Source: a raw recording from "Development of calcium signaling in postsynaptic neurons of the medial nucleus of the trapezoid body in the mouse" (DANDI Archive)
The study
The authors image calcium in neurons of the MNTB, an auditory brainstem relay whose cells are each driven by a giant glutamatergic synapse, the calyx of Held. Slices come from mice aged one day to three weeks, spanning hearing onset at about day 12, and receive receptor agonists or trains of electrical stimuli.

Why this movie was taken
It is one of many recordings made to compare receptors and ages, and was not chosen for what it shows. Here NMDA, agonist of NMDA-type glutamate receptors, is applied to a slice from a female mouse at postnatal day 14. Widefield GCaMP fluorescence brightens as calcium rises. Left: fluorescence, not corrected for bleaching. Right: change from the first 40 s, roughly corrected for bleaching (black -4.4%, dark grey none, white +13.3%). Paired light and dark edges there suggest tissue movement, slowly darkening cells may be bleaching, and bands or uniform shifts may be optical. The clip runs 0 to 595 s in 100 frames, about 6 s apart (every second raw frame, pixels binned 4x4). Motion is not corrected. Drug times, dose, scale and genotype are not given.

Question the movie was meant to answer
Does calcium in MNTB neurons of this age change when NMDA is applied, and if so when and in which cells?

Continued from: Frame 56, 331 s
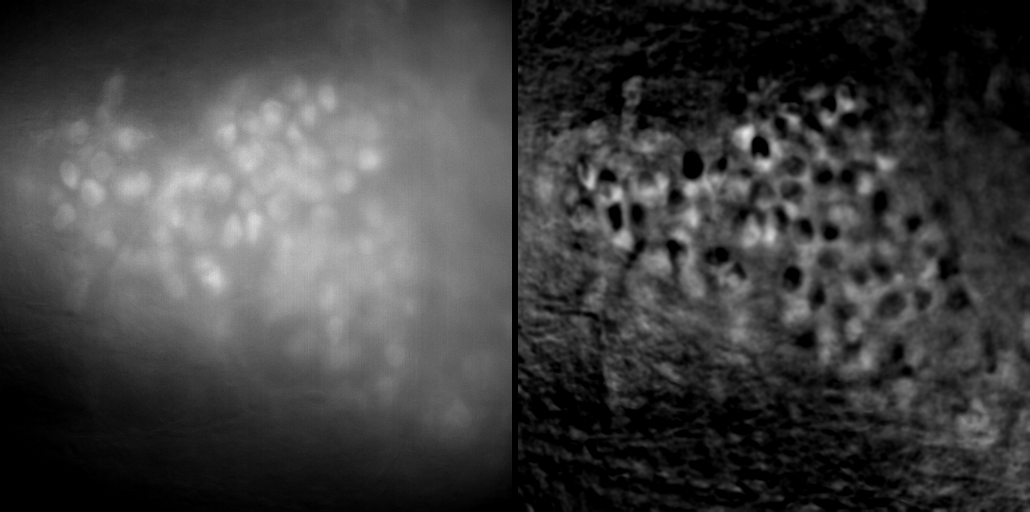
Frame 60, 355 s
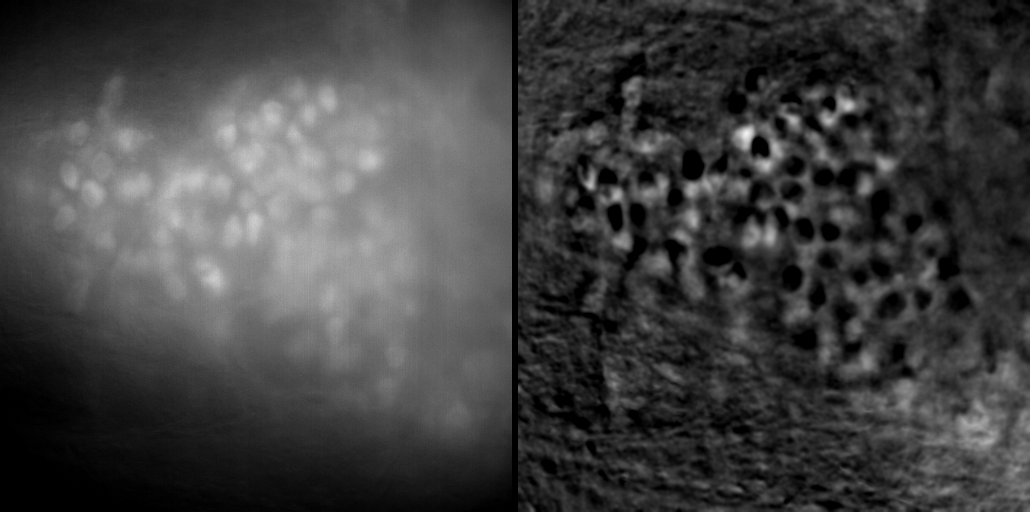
The MNTB neurons resume losing signal between 331 and 355 s, after the pause around 325 s. Somata darken gradually and cell by cell. One at the cluster's edge away from the haze goes from patchy to uniformly dark by about 349 s, and several grey ones mid-cluster and toward the haze deepen through 355 s. The nucleus as a whole loses 2 to 3% over most of its extent, while the tissue outside pales, mostly in the last 6 s, so a field-wide dimming cannot explain the loss.

Lingering calcium being pumped out as NMDA entry wanes could account for part of this. Many of these cells were already below baseline, however, so bleaching, defocus or dilution of GCaMP by swelling probably contributes. The nucleus is still creeping slowly in the same direction, and the established dark outlines stay put only because they mark where somata lay in the opening frames.

A pale pair mid-cluster persists. In raw fluorescence these are two elongated somata that were blurred at the start and have since come into focus, so they are not evidence of lasting high calcium. The patches beyond the cluster brighten only with their surroundings, which is not convincing as a second response.

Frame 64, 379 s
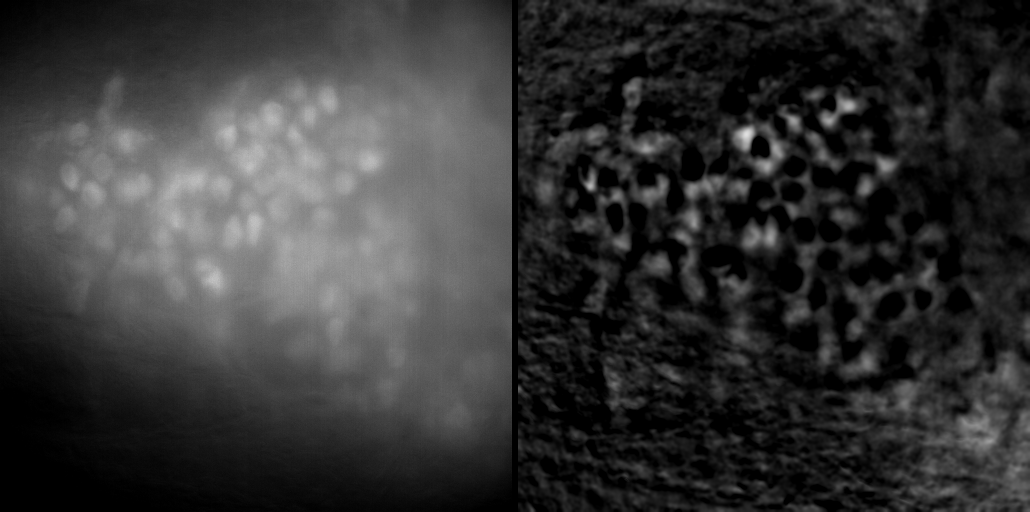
The MNTB neurons keep losing fluorescence from 355 to 379 s, but now the tissue around them darkens too, so less of the loss can be assigned to calcium. In the lobe nearest the patches beyond the cluster, several grey or mottled somata become uniformly dark, mostly by about 367 s, while gaps between them stay paler. That local contrast still fits a cellular component. However, a field-wide dimming could also push these already dim cells to the bottom of the display range, where any further fall is hidden.

Calcium extrusion could contribute to the late fading, but continued decline below baseline points more to bleaching, defocus or dilution of GCaMP by swelling. The patches beyond the cluster dim with their surroundings, so the paling at 355 s was probably transient and optical. The pale mid-cluster pair persists, and no soma newly fills in, giving no sign of a second calcium rise or delayed calcium overload.

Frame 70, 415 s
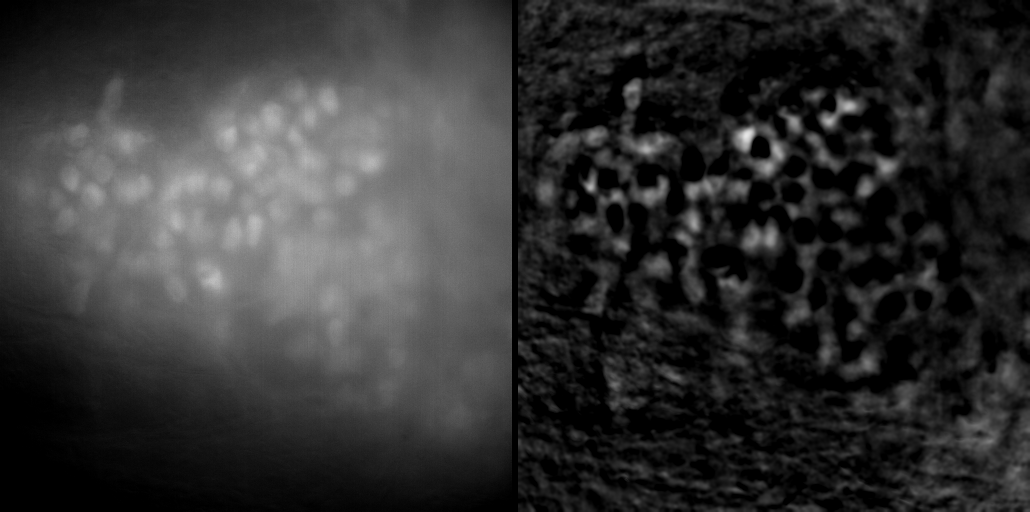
The MNTB neurons did not visibly change their calcium between 379 and 415 s. The dark somata, the paler spaces between them and the pale mid-cluster pair all keep their pattern, and no cell body newly fills in. The fading described through 379 s has slowed to less than half its earlier rate, about 1 to 2% across the nucleus in 36 s, close to that of neighbouring tissue. That would fit extrusion having largely finished after NMDA entry waned, leaving mainly bleaching, but many somata already sit at the bottom of the display range, where further loss would not show.

At 397 s the dim tissue outside the nucleus darkens sharply and recovers by 403 s, while the cells keep their contrast, so this repeats the optical dip at 186 s. The patches beyond the cluster end slightly dimmer, mostly after 403 s. If they carry calcium signal, this could be slow recovery, but nearby tissue also dims a little. The fixed pale and dark pattern reflects where cells lay in the opening frames rather than ongoing signalling, and the tissue itself is still creeping slowly.

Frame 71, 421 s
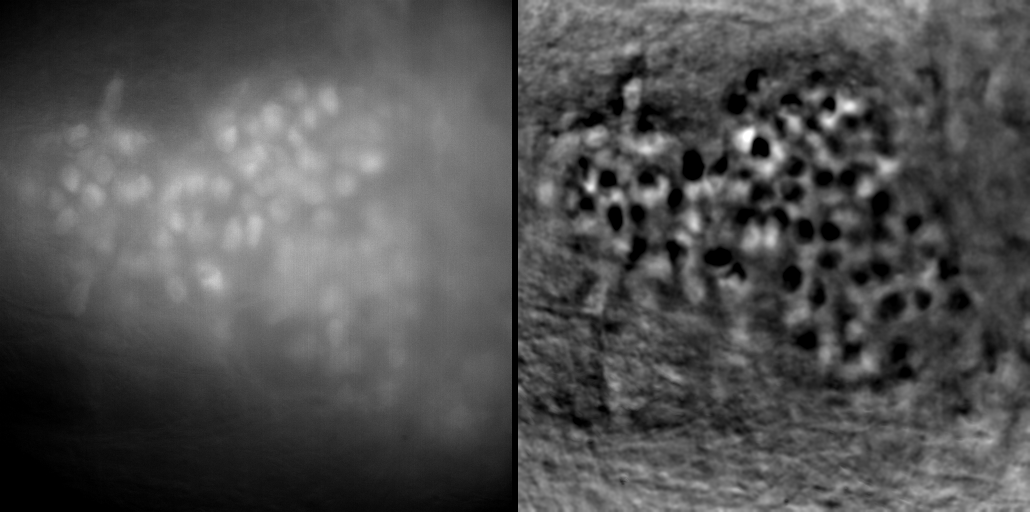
The MNTB neurons show no new calcium response between 415 and 421 s. The whole field pales within one frame, most strongly as a fraction in the dim, cell-poor tissue outside the nucleus, while somata in raw fluorescence keep their shapes and relative brightness. The nucleus itself gains about 3% almost evenly, the reverse of the field-wide drop at 331 s. Calcium entry should favour cell bodies and their processes, so this is probably illumination or light collection returning toward its earlier level.

The shift does reveal something about the cells: many that looked uniformly dark now show smaller dark cores with greyer margins, so part of the deep darkening in the 379 and 415 s notes was field-wide dimming rather than cellular loss. The cores still lie below baseline, which fits somata that have left their opening position and focus, perhaps with bleaching or swelling, better than calcium below rest. The pale mid-cluster pair persists beside them as newly focused cells.

The patches beyond the cluster stand out less from their paler surroundings, but added stray light could mask them, so this is not clear recovery.

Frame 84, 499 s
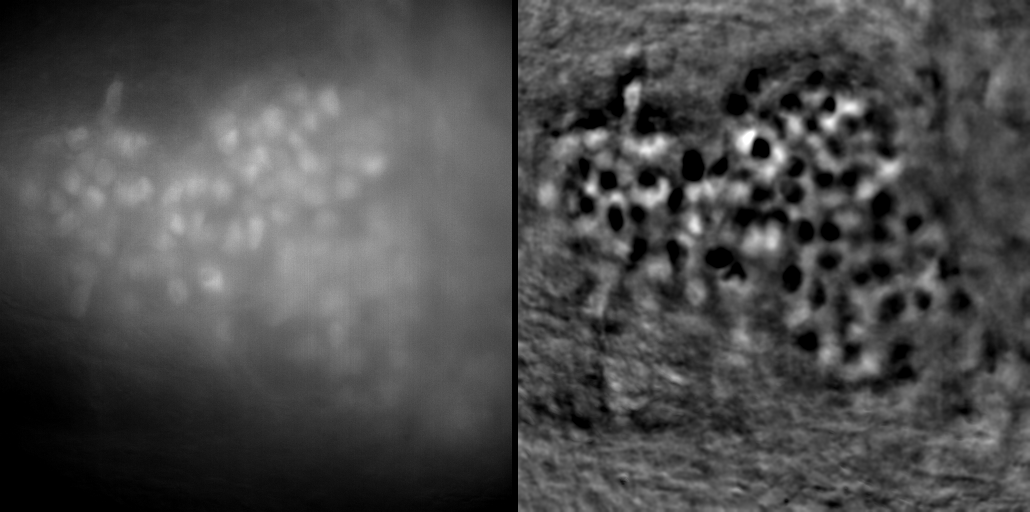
The MNTB neurons show no new calcium response from 421 to 499 s. In the dim tissue outside, about half of the paling at 421 s has gone by 427 s. The nucleus keeps nearly all of its step, so that change was largely a lasting shift in illumination or light collection, with a briefer stray-light flicker on top. The dark somatic cores, paler gaps and pale mid-cluster pair then hold their pattern for over a minute while the nucleus fades slowly with its surroundings. No cell body newly fills in, and the patches beyond the cluster show no clear separate rise.

This stable pattern is not active signalling, but neither does it mean the tissue is still, because it largely records where somata lay at the start. In raw fluorescence every part of the nucleus keeps creeping in one direction, by about a tenth of a soma diameter at the far end, where the elongated structure sharpens as nearby somata blur. Focus is therefore still changing.

The absence of a second or delayed rise fits a response that ended after NMDA entry waned, with no sign of calcium overload. Full return to rest cannot be shown, because the somata no longer match their original focus and position.

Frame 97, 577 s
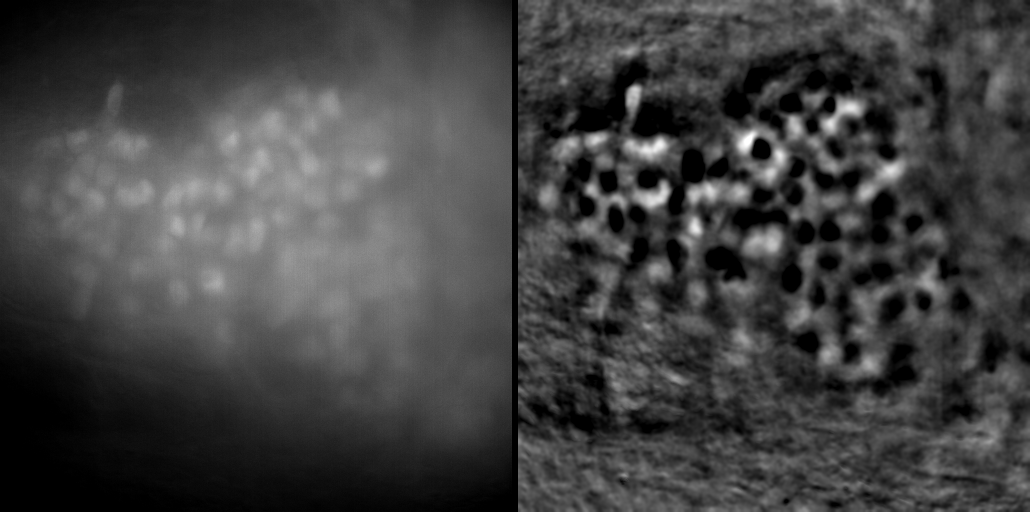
The MNTB neurons show no new calcium response between 499 and 577 s. The dark somatic cores, paler gaps and pale mid-cluster pair keep their pattern, and no cell body newly fills in. The tissue outside the nucleus darkens around 511, 541 and 571 s and recovers each time, while neighbouring somata keep their contrast, so these are probably more of the optical swings seen earlier. The patches beyond the cluster follow their surroundings, with no separate rise.

In raw fluorescence, several somata, including a ring-like one, look softer by the end, and the nucleus continues its slow creep. Loss of edge sharpness suggests a slow focal drift more than falling calcium, so the tissue has not settled.

This long quiet period still fits one response, beginning around 150 s and subsiding from about 192 s on the haze side and after about 228 s at the far end, as NMDA entry waned. It gives no sign of delayed calcium overload, but focus change and bleaching still prevent a reliable test of return to rest.

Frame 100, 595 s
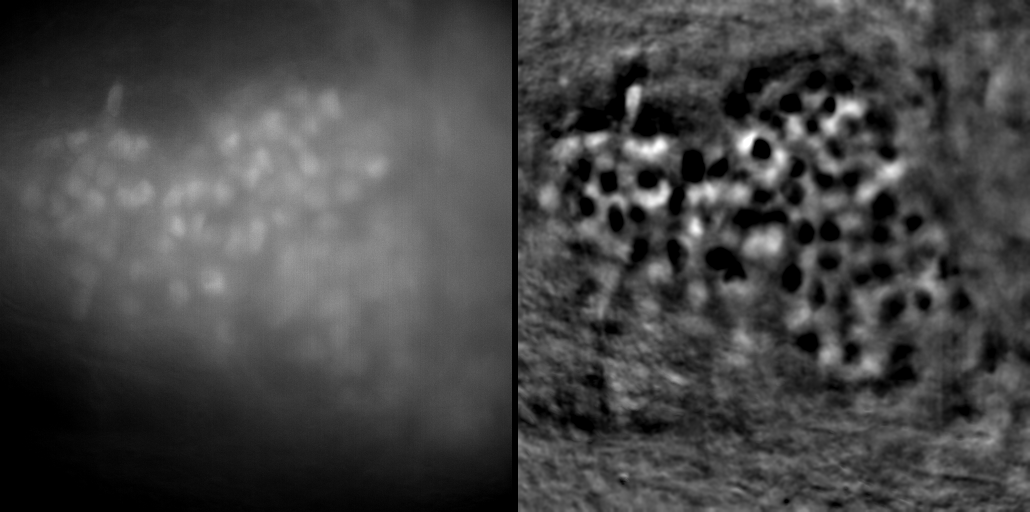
The MNTB neurons end the recording without a new calcium response: from 577 to 595 s the dark somatic cores, paler gaps and pale mid-cluster pair hold their pattern, and no cell body newly fills in. Small shifts in the haze and the outlying patches are no larger than earlier optical flicker. Movement over these 18 s is only a small fraction of a soma diameter, but the slow creep has not stopped.

Across the movie, the best-supported response remains the staggered somatic rise from about 150 s, broad by 168 to 180 s and latest at the far end, where it peaks near 228 s. This suggests that many neurons two days past hearing onset still raise calcium when NMDA is applied. Without blockers or the drug time, direct receptor entry cannot be separated from voltage-gated entry or network excitation, nor true delay from drug access. The later fading probably includes calcium clearance, but the cells in focus at the end are largely not those in focus at the start, so its extent, and the number of non-responders, remain unresolved.

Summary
MNTB principal neurons receive glutamate from the calyx of Held. Their NMDA receptors admit calcium once depolarization relieves magnesium block, and applied NMDA reaches these receptors without the calyx. At rest, and through about 138 s, no soma showed a convincing GCaMP rise, although the tissue began shifting from about 30 s. Patches beyond the cluster brightened at 144 s, about a dozen somata together at 150 s, and much of the nucleus by 168 to 180 s. Signal peaked near 192 s on the haze side, about 210 s mid-nucleus and 228 s at the far end, typically 6 to 7% above the level just before onset. It then declined until about 380 s, faster than neighbouring tissue. Pumps and exchangers probably cleared calcium as entry waned through washout or desensitization. Meanwhile the nucleus crept steadily and passed through focus until the end, so different somata were in view. The dark outlines and paler gaps late in the movie mainly record where cells lay at the start, not calcium below rest. Field-wide steps at 331 and 421 s were optical. No second rise appeared.

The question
The movie answers this partly. Calcium probably does rise in many MNTB neurons at day 14: separate somata fill in at 150 to 156 s, and the 168 to 192 s frames show a population response, strongest in the haze-side half. The 198 to 228 s frames show late far-end responders. Neighbouring somata behaved differently and several brightened in raw fluorescence, so optical shifts alone cannot explain it. Three other NMDA recordings from day-14 mice also begin rising between about 150 and 175 s, which supports drug arrival as the trigger, but latency is unknown without the drug time, and no vehicle or blocker control was seen. Non-responders cannot be counted: the persistently dark soma gained less than 2% while its neighbours gained several times more, but it was also leaving focus. The 288 to 595 s frames cannot establish recovery to rest.

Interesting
1. The response was staggered, with far-end somata peaking about 36 s after haze-side cells. This could reflect drug access, or differences in receptors or excitability, perhaps along the tonotopic axis. I am fairly sure of the stagger and unsure of its cause. Reversing the bath flow, or puffing NMDA onto single cells, would test it.

2. Patches beyond the cluster brightened before most somata, peaked at about 162 to 168 s and were still pale at 319 s. They could be other neurons, dendrites or glia with a longer calcium load. I am fairly sure of the early rise, but less sure of its duration or the cells' identity. Cell-type markers, focal stacks and tetrodotoxin would help.

3. The tissue's sideways drift reversed along one axis at about the time calcium rose, and the focal change then sped up. NMDA-driven swelling could contribute, but movement began well before the rise, and other recordings drift too, so I consider this speculative. Vehicle controls, volumetric imaging with a calcium-insensitive fluorophore, and low-chloride solution would separate swelling from drift.

